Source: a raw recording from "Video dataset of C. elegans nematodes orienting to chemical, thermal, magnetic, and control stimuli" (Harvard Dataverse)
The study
The authors film groups of wild-type adult C. elegans in chemical, thermal or magnetic gradients and in control conditions, to compare how the animals move in each.

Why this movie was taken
It is one of many repeat assays, not chosen for what it shows. Nominally 20-30 day-1 adult N2 worms, raised at 25 C, were placed in a droplet at the centre of a 10 cm square of agar, at about 23 C. The gradient (0.5 C/cm, 20 to 25 C edge to edge) is present throughout; its direction in the image is unknown. Worms can crawl away only once the droplet is absorbed, at an unrecorded time. Single low-magnification greyscale view, no markers: worms are small bright curves that merge when clumped and may leave or re-enter. Only the central ~36 mm is seen (about 56 µm/pixel, inferred). 360 frames, 5 s apart, about 30 min (inferred; no timestamps). Body undulations are not resolved. Background subtraction dims worms that stay put for nearly the whole movie and leaves dark halos around clumps; fixed lines, rings or dots are taken to be plate features, reflections or marks.

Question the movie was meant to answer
How do the worms move and distribute over time in a thermal gradient, and is any direction favoured?

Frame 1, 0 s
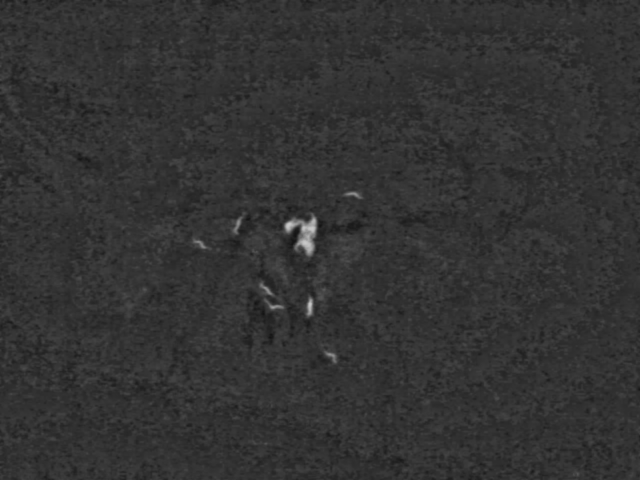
The system is a group of young adult C. elegans, each about 1 mm long, released together on a shallow thermal gradient. A worm crawls by passing dorsoventral bends along its body-wall muscles, and it changes course through reversals, sharp turns and gradual curving. From other work, the AFD neurons in the head are the main thermosensors. Below the preferred temperature their activity rises on warming and falls on cooling (PMC8139836), relative to a set point shaped by rearing temperature, and through interneurons such as AIY they alter turning and steering. At 0.5 C/cm a worm spans only about 0.05 C, so it probably has to compare temperatures over time as it travels. These animals were raised at 25 C and start near 23 C, so a drift toward warmth is plausible, though such drift is often weak and varies between assays.

Most worms are probably still in the bright clump, where touching bodies cannot be counted, but some are already out on the agar: about seven separate worms or small pairs lie within roughly 7 mm of it. Most of these are bent, as crawling worms would be, but one frame cannot show movement, so it cannot tell whether they are leaving or returning. They lie on several sides of the clump, more of them on one side, which is too few to show a preference. Whether the clump is still held by liquid or by contact between worms is unclear.

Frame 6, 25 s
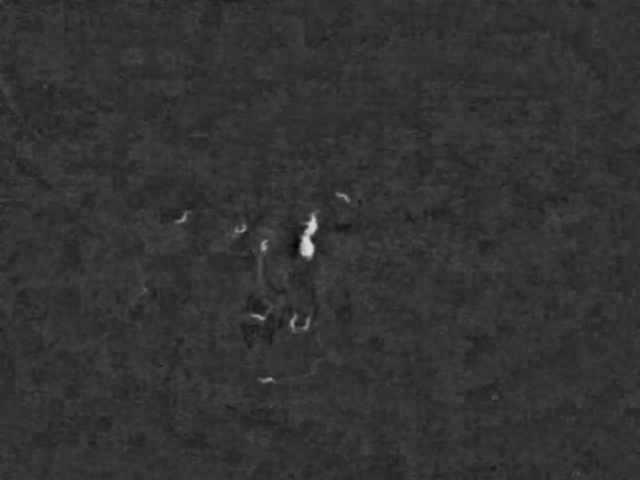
The separate worms are crawling freely, so the agar around the clump no longer holds them, though each is still changing course often. The farthest one below the clump swings round and then runs steadily, covering nearly 4 mm at about 0.15 mm/s, a normal crawling speed. The worm above the clump moves outward, bends sharply and comes back, as in a reversal or sharp turn. Another runs about 2.5 mm, then nearly stops, leaving a faint trail that may be a groove or liquid film on the agar. The thick worm below the clump separates into what look like two animals, so about eight are now outside.

No worm visibly leaves the clump. Its open arms fold into a compact, elongated mass within about 10 s, showing active bodies inside, perhaps drawn together by surface tension in remaining liquid. Headings differ between animals, so no thermal bias is evident, and frequent turning this early probably reflects local search after release.

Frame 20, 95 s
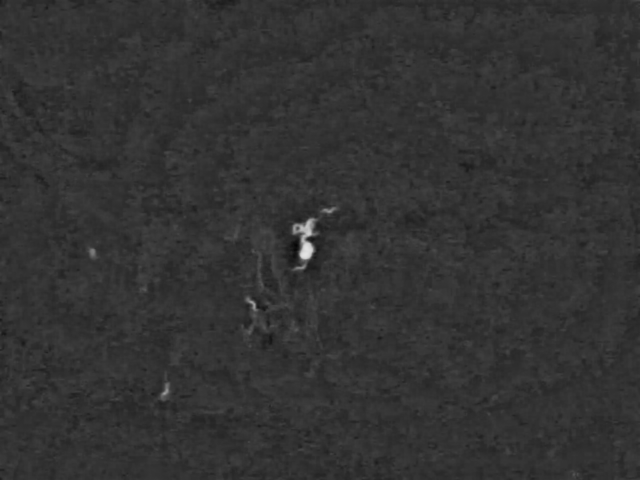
The group draws in rather than spreading: most of the worms outside rejoin the clump, so about eight separate animals fall to three, plus one at its upper edge that may be pulling away. The pair below crawls up to it, others arrive from the side, and the worm that had been above circles back and is last seen separate at 70 s. N2 adults aggregate little on food, so chance return during tight local turning, capillary capture by residual liquid, or attraction to neighbours' chemical cues are possible causes; in other work, indole ascarosides attract N2 hermaphrodites (PMC3254649). The lower mass becomes a smooth ball while bodies above it loop and bend, suggesting that liquid still binds part of it.

One free worm runs outward at about 0.12 mm/s, then slows and turns roughly 12 mm away; a second changes heading several times; a third lingers below the clump. Both distant worms lie on the same side, but two animals cannot establish thermotaxis.

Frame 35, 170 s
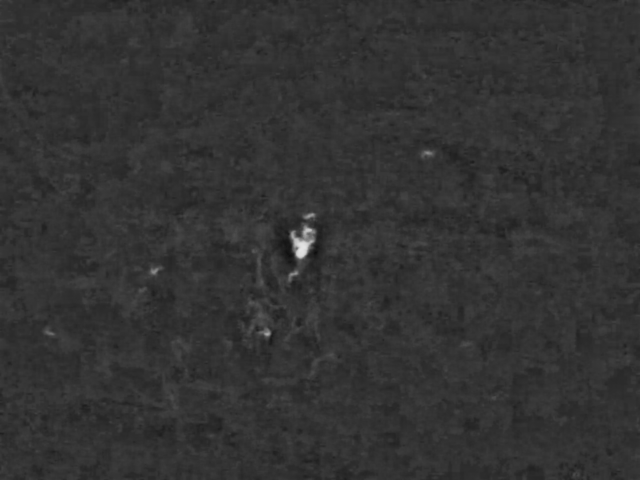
The balance starts to shift from gathering to leaving, as bodies work free of the clump. The worm at its upper edge does depart, slowly at first, then in a nearly straight run of about 6 mm at 0.1 mm/s. By 170 s two more appear just detached, one at each end, though earlier leavers came back. The smooth ball loses its roundness and active arms spread from it, so residual liquid is probably draining and weakening its hold. Uneven pushing by the worms inside could look the same.

The free animals alternate runs with reorientations. One turns, heads away, becomes compact at 145 s, as in a deep omega turn, then resumes, ending about 15 mm out. Another dwells, then from 145 s runs about 2.5 mm back toward the clump. A third curls and uncurls, travelling under 2 mm, probably still in local search. Their headings oppose one another, which argues against strong shared thermotactic steering so far, though a weak bias could not be seen in so few animals.

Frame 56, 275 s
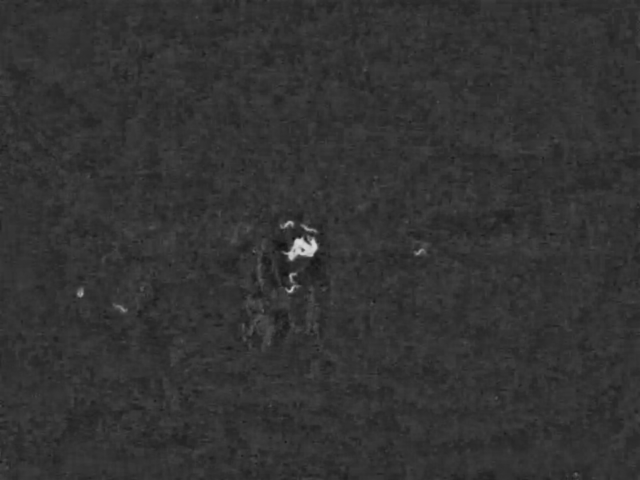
The clump is loosening, although few worms have escaped. The upper detached worm noted at 170 s curls and by 205 s is back against the clump, so its detachment was temporary. From 240 s gaps open between the bodies and individual worms reach outward; one crawls right across the top of the clump, and by 275 s two lie free above. The smooth ball is gone, as expected if draining liquid no longer pulls the bodies together, though active pushing may help. The worm just below the clump holds one bent posture on the spot for about 100 s, a true pause rather than a search, and changes shape only around 275 s, when another worm crawls up to it.

Travel away from the group is also readily undone. The worm that had run off to one side curves back in a wide arc at roughly 0.1 mm/s, then veers away again by 275 s. The lingering worm below stays put until about 220 s, then crawls some 3 mm back. On the far side, one worm makes a quick run and turns inward; the other advances slowly, backtracks and resumes. These paths suit local search after removal from food; no shared thermal direction is evident among seven free animals.

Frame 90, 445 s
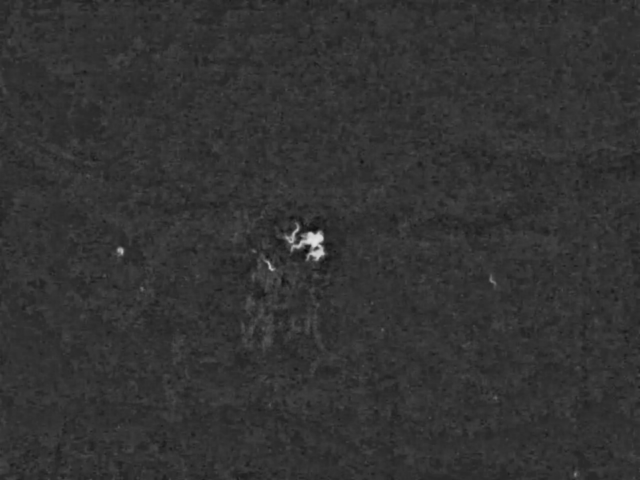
The group still recaptures nearby worms more readily than it releases them, leaving three clearly separate animals in view instead of seven. The two worms above merge back into the clump by 305 s, and those around its lower edge come and go. One remains nearby, folding compactly at 360 s and then bending and turning within about a millimetre or two. The clump opens into loops, then extends arms and forms two lobes, so its bodies are active even though few escape. A thin liquid film, entanglement, or attraction to neighbours' cues could explain this cohesion; the loss of the smooth ball at 275 s did not mean that the worms were free.

Farther away, one worm runs outward and is gone by 360 s, probably across the edge of view. Its neighbour turns aside, then lingers from 330 s, ending curled. On the opposite side, another covers about 2.5 mm in 30 s, then slows and curls at 390 s. These opposed runs and pauses fit individual search, and still reveal no shared thermal bias.

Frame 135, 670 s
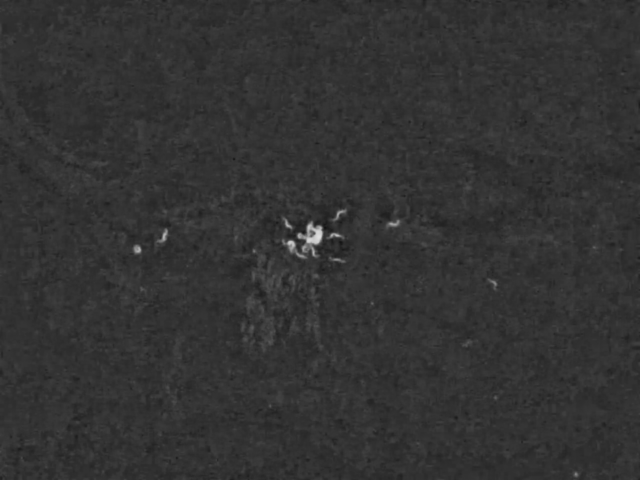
The group now releases worms somewhat faster than it recaptures them: about eight lie clearly separate at 670 s, against three before, four of them within about 2 mm of the clump on different sides. The clump stays compact until 630 s, then opens around a gap, so contact or residual liquid may be loosening its hold. Earlier releases were reversed, so this is not yet lasting dispersal.

The leavers make real runs but do not keep going. One goes out about 8 mm at roughly 0.1 mm/s, then by 595 s turns back some 2 mm and lingers. On the opposite side another covers about 3 mm in 30 s before heading back inward by 670 s. Such reversals of course suit local search better than steady thermotaxis, and the opposed runs show no shared bias.

Other worms hardly travel. One stays beside the clump in one posture from 480 s, probably pausing or sluggish. Another lies coiled in a small closed loop at the clump's flank from about 500 s to at least 640 s, far too long for an omega turn, which takes seconds; a neighbour finally touches it without at once uncoiling it. Both older outliers curl and uncurl within a millimetre or so.

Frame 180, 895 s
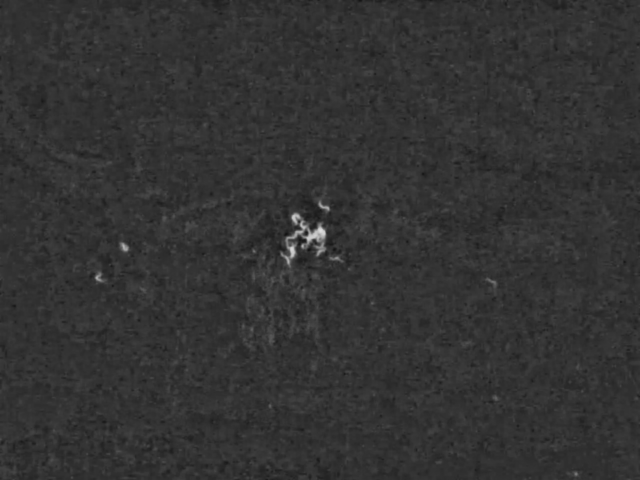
The group takes back most of its recent leavers, so the faster release seen at 670 s did not last: about five worms are clearly separate, against eight. The worm that was heading inward first curls and turns outward about 1.5 mm, then from 715 s runs some 3 mm straight back, reaching the still worm beside the clump by 730 s and merging with the group's edge. Another leaves below about 830 s, loops nearly 3 mm out through a tight curl, and is back against the clump by 880 s, a complete round trip of about 4.6 mm in 50 s. Worms that slip out above from about 845 s also stay within 3 mm and mostly return.

The clump stays dense until 780 s, then opens into a branching network of bent bodies. This fits thinning liquid and active pushing, but worms still touch and may be held by a film or neighbours' cues.

Of the two outliers on one side, one barely travels while the other runs nearly 3 mm, doubles back and goes out again. The opposite outlier and the worm beside the clump hardly move, the latter even when touched, so both are probably quiescent or sluggish. No thermal bias is evident.

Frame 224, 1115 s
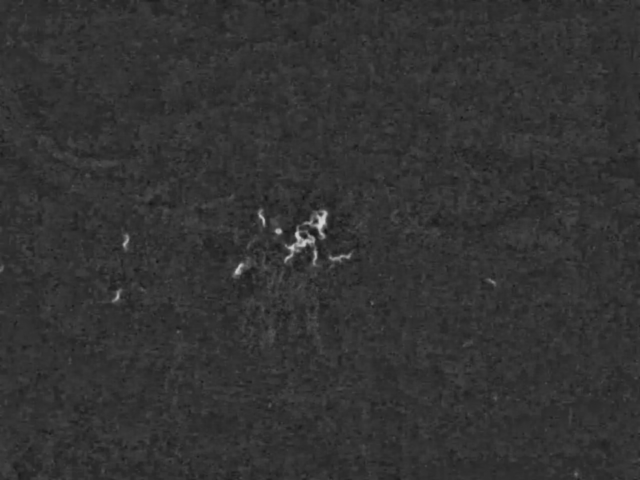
The group releases worms again and loosens from within: about eight or nine animals are clearly separate at 1115 s, against five. A dense core persists until about 1050 s while worms peel off around it. By 1115 s only a thin, open network of bent bodies remains. This fits thinning liquid or fewer contacts, but the worms still touch. Contact can also hold away from the core: at 1040 s a leaver crawls up to the still worm beside the clump, and instead of passing on it stays joined to it for the rest of the interval, the pair stretching from a cross into a line.

The other leavers dwell rather than disperse. The farthest of them drifts only about 1.5 mm from 970 s, ending roughly 4 mm out. Another moves out above the clump by 1040 s and is no longer separate by 1080 s, too soon to have left view, so it probably rejoined.

One outlier uncurls by 1005 s but hardly travels, its neighbour shifts about a millimetre, and the opposite one stays still. A worm reaches the edge of view by 1005 s and lingers there. About six separate animals now lie toward that side, but with such short travel and an unknown gradient direction, this could be chance.

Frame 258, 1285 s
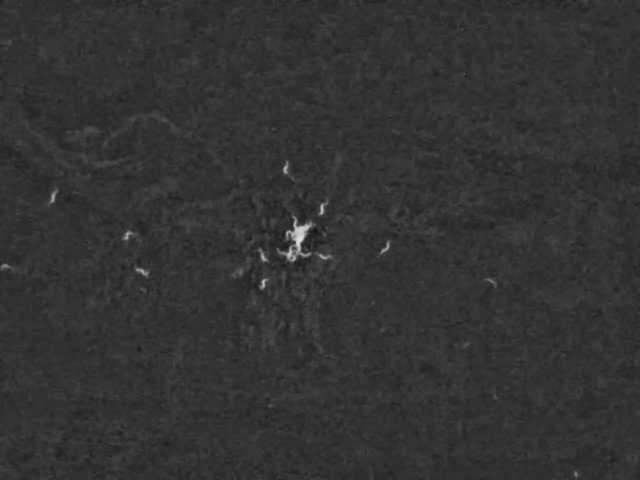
One worm now breaks from local search into a long, fast run, while the group first tightens and then releases others. From 1115 s this worm, the one that lay above the clump, runs some 15 mm in a broad arc in 90 s, about 0.16 mm/s. A matching faint trail is probably a groove or film on the agar. It then loops within 2-3 mm for nearly a minute, and from about 1265 s sets off nearly 4 mm on a new course, neither back to the group nor along its old heading, unlike steady thermotaxis. Four distant worms now lie toward that side against one opposite, a possible but unproven bias.

The open network closes into a dense mass by 1200 s, before extending arms again. This weakens the earlier idea that steadily thinning liquid was loosening it; active rearrangement is likely. Another leaver returns from above, yet about ten worms are separate by 1285 s.

The two outliers meet, touch at about 1245-1265 s, then part. By contrast the pair beside the clump stays joined until about 1225 s, some 180 s after first contact. The long-still partner then begins to shift. Contact alone therefore need not hold worms together but can last minutes; a sluggish partner, local liquid or cues may decide which. The opposite outlier hardly moves.

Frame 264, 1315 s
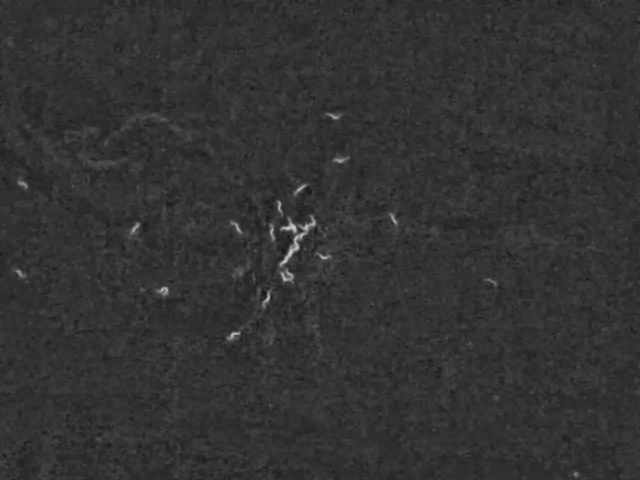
The group breaks up faster than at any earlier point: within 30 s the dense mass stretches into a thin, branched chain, and about fifteen worms are clearly separate, against ten. Worms peel off in succession from several places along it, mainly after 1295 s. Such sudden opening fits active pushing that breaks weak liquid bridges, with each departure leaving fewer contacts, though the earlier network closed again and this one could too.

The leavers now make real runs rather than staying beside the group. Above, two worms already outside travel about 4 mm and 3 mm at roughly 0.15 and 0.1 mm/s, with a third starting out behind them. Below, one runs over 3 mm and another follows a similar line, perhaps along its track or simply the way their bodies pointed at release. Because these runs oppose each other, they suggest release from the group more than shared thermotaxis.

The earlier long-distance runner heads outward, then stops short of the edge; another outlier moves inward and curls. The opposite outlier remains still.

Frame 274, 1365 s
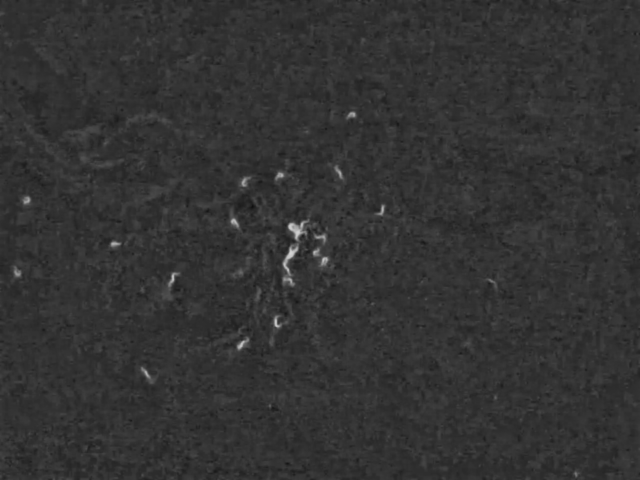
The breakup now holds longer than earlier ones: about eighteen worms are separate, against fifteen, and the chain thins and nearly or fully splits into an upper tangle and a lower strand by 1365 s. A few worms come free along one flank but stay within about 2 mm. The upper tangle still folds tightly, so recapture remains possible.

The outward runs mostly end in reorientation. The leading worm below covers about 5 mm at 0.14 mm/s, then slows from 1350 s and swings round. Its follower goes about 3 mm and turns back; a third leaves after 1330 s and soon curls. Above, one leaver bends back inward, then outward again. This supports local search.

Two worms above apparently meet around 1340-1350 s and part, again showing that contact alone need not hold them. Five distant worms now lie toward the already favoured side, still too few for thermotaxis to be inferred; the opposite outlier stays still.

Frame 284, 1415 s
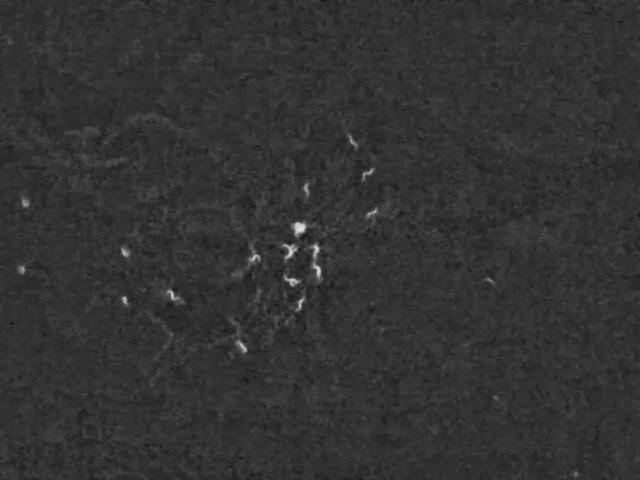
The group finishes splitting: the lower strand breaks into individual worms and small pairs by about 1400 s, while the upper tangle tightens into one compact ball. These bodies unravel within millimetres of bodies that pack together, so a simple, uniform drying of the agar is unlikely to explain both. A local liquid film or mutual entanglement may hold the ball.

Freed worms still crowd together rather than disperse. One of the leavers below turns back and crawls about 3 mm to the group by 1400 s. The two worms on one flank also move inward and meet near 1385 s, after which one appears to pass on into the group. Another worm sets out below by 1415 s.

The leading worm below travels about 6 mm at 0.12 mm/s in two legs: first some 2.5 mm back toward the group, then, after a sharp bend near 1385 s, away toward the already favoured side, while its neighbour loops within about 1.5 mm. The worms above mostly turn inward or linger. Five distant worms still lie on the favoured side, most of them barely travelling, and the opposite outlier is still, so local search remains the better explanation than thermotaxis.

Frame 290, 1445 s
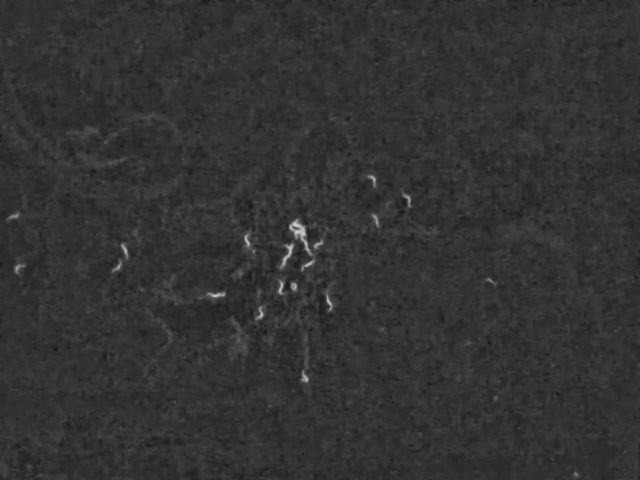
The group neither disperses nor settles: the ball opens within about 15 s of taking in a worm that returned from above by 1425 s. From 1430 s its bodies loop outward, and by 1435 s a neighbouring strand joins it in a chain. The split described at 1415 s was therefore not final, and such quick repacking suggests active bodies in weak, renewable contact rather than progressive drying.

The clearest run is below, where the latest leaver travels about 4 mm at 0.14 mm/s, then slows and shortens by 1445 s, perhaps starting to turn. Another worm there bends tightly at 1420-1425 s, as in an omega turn, then crawls about 2 mm back. The outlier next to the leading worm, until now looping almost in place, comes steadily inward about 2.5 mm, which weakens any case for the favoured side. The leading worm itself pauses, then moves about 2.5 mm further along that side without coming back. Nearer the group, one worm stays coiled in a ring from 1435 s.

Two worms above meet around 1425 s and part by 1440 s. The outliers still show no shared thermal heading.

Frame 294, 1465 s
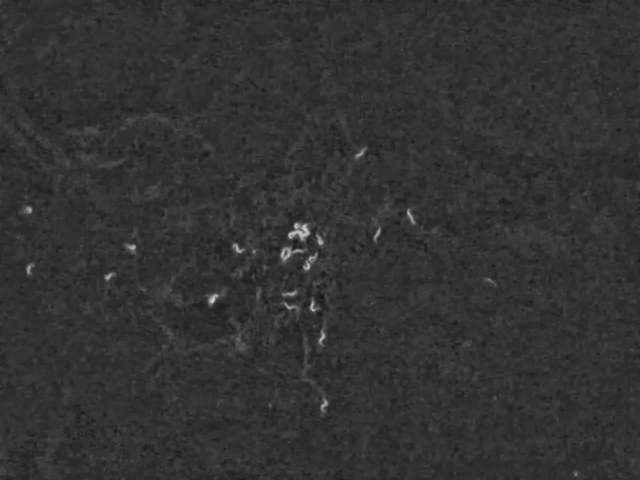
The chain breaks apart again, so the linkage seen at 1445 s was brief. By 1450 s the strand reaching down from the ball has separated, and by 1465 s the ball has loosened into lobes of only a few bodies. About twenty worms or closely spaced bodies now lie outside it, but most stay within a few millimetres. Bodies just below still coil against neighbours, so weak contacts keep forming as others fail.

Two worms show reorientation between runs. The latest leaver below, already shortening at 1445 s, is a compact dot at 1450 s, then emerges on a new, slanting course outward at about 0.12 mm/s. A worm above does the same and runs about 1.7 mm outward. Tight curling lasting only seconds fits omega turns, which probably reset heading through strong one-sided body-wall muscle contraction. The ring-shaped worm also uncoils, so it was not stuck.

Nearby, one worm runs outward while another heads inward. The touching outlier pair parts, and no shared thermal heading emerges.

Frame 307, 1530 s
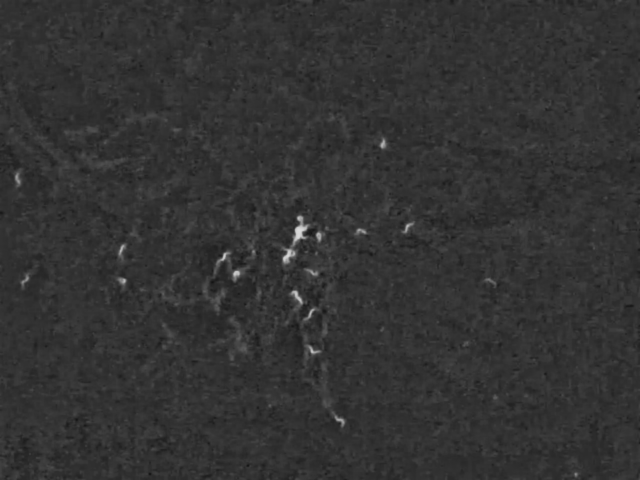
The group partly recaptures its members: about sixteen worms are clearly separate, against twenty, and a strand of bodies bridges the two remaining knots by 1530 s. The upper lobes close into a ball by 1475 s, then stretch out again from 1500 s, while looser worms just below draw into a tight knot by 1510 s. This supports the weak, renewable contacts proposed earlier. Whether liquid or neighbours' cues draw the worms back cannot be told.

Far below, a leaver runs almost straight toward the worm ahead at up to 0.18 mm/s. They touch near 1485 s and part by 1500 s; one then runs over 2.5 mm outward. Two mid-distance outliers also nearly touch and separate, so brief encounters alone do not hold worms.

Elsewhere, local search dominates: one worm beyond the group's flank curls into a dot at 1510 s and straightens within 20 s, probably an omega turn. The favoured-side worm nearest the edge of view runs out to it by 1500 s, then turns back inward. No shared thermal heading emerges.

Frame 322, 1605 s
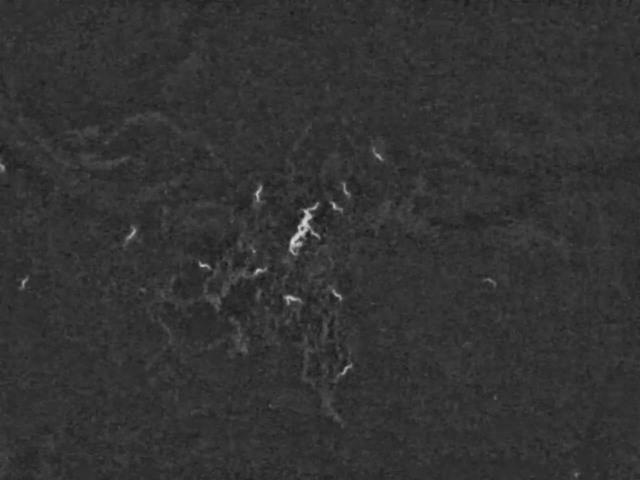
The group is still exchanging members rather than dispersing: several outlying worms turn back from different sides, leaving about thirteen clearly separate against sixteen. The two bridged knots draw into one elongated mass by about 1570 s, then from 1580 s bodies loop outward, leaving an open tangle by 1605 s. This is another round of the renewable contacts seen before.

The inward runs are long. One worm below arcs up over about 10 mm at roughly 0.17 mm/s, past the group's flank, and reaches its upper side by 1590 s. The farthest worm below returns about 7 mm, passing another near 1570 s without stopping. A third travels about 5 mm inward from the favoured side, further weakening that bias. Turning during local search could explain these returns, as could attraction to the group. Yet not every nearby worm is drawn in: one just below the group holds its place for most of the interval.

Others reorient or leave: one above curls tightly at 1580 s, probably an omega turn, then runs 3 mm on a new course. The worm at the view's edge disappears by 1555 s; one reappears there by 1605 s.

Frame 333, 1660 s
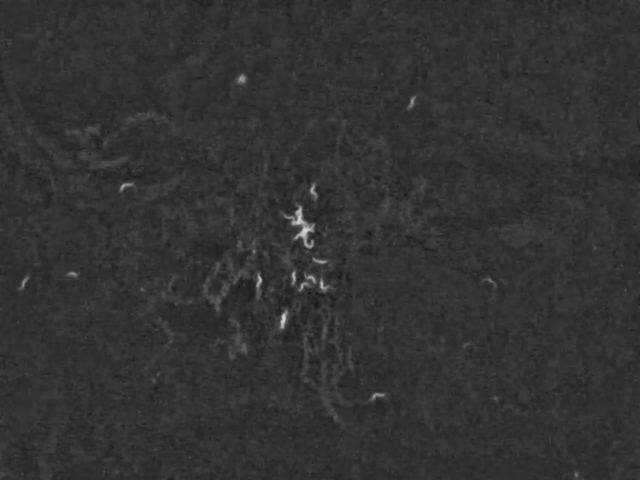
The group loosens again without repacking: its core shrinks to a small, branched tangle and never closes into a ball, while about fifteen worms are separate, against thirteen. Bodies come free mostly below from about 1630 s, and at least five stay bending within roughly 4 mm of it, probably still in local search and open to recapture. Two worms above lie side by side near 1625 s, then part; one seems to rejoin the tangle by 1640 s. Another couple below may still be aligned as one thick body.

Farther out, runs are fast but short-lived. One worm above travels about 6 mm outward in 40 s, about 0.15 mm/s, becomes a dot at 1650 s, then heads inward, probably after an omega turn. Its neighbour runs about 6.5 mm and is compact at 1660 s. On the favoured side, one worm crawls 7 mm inward from the edge of view while another moves 4 mm outward, which argues against a shared thermal heading. The two stillest outliers remain in place.

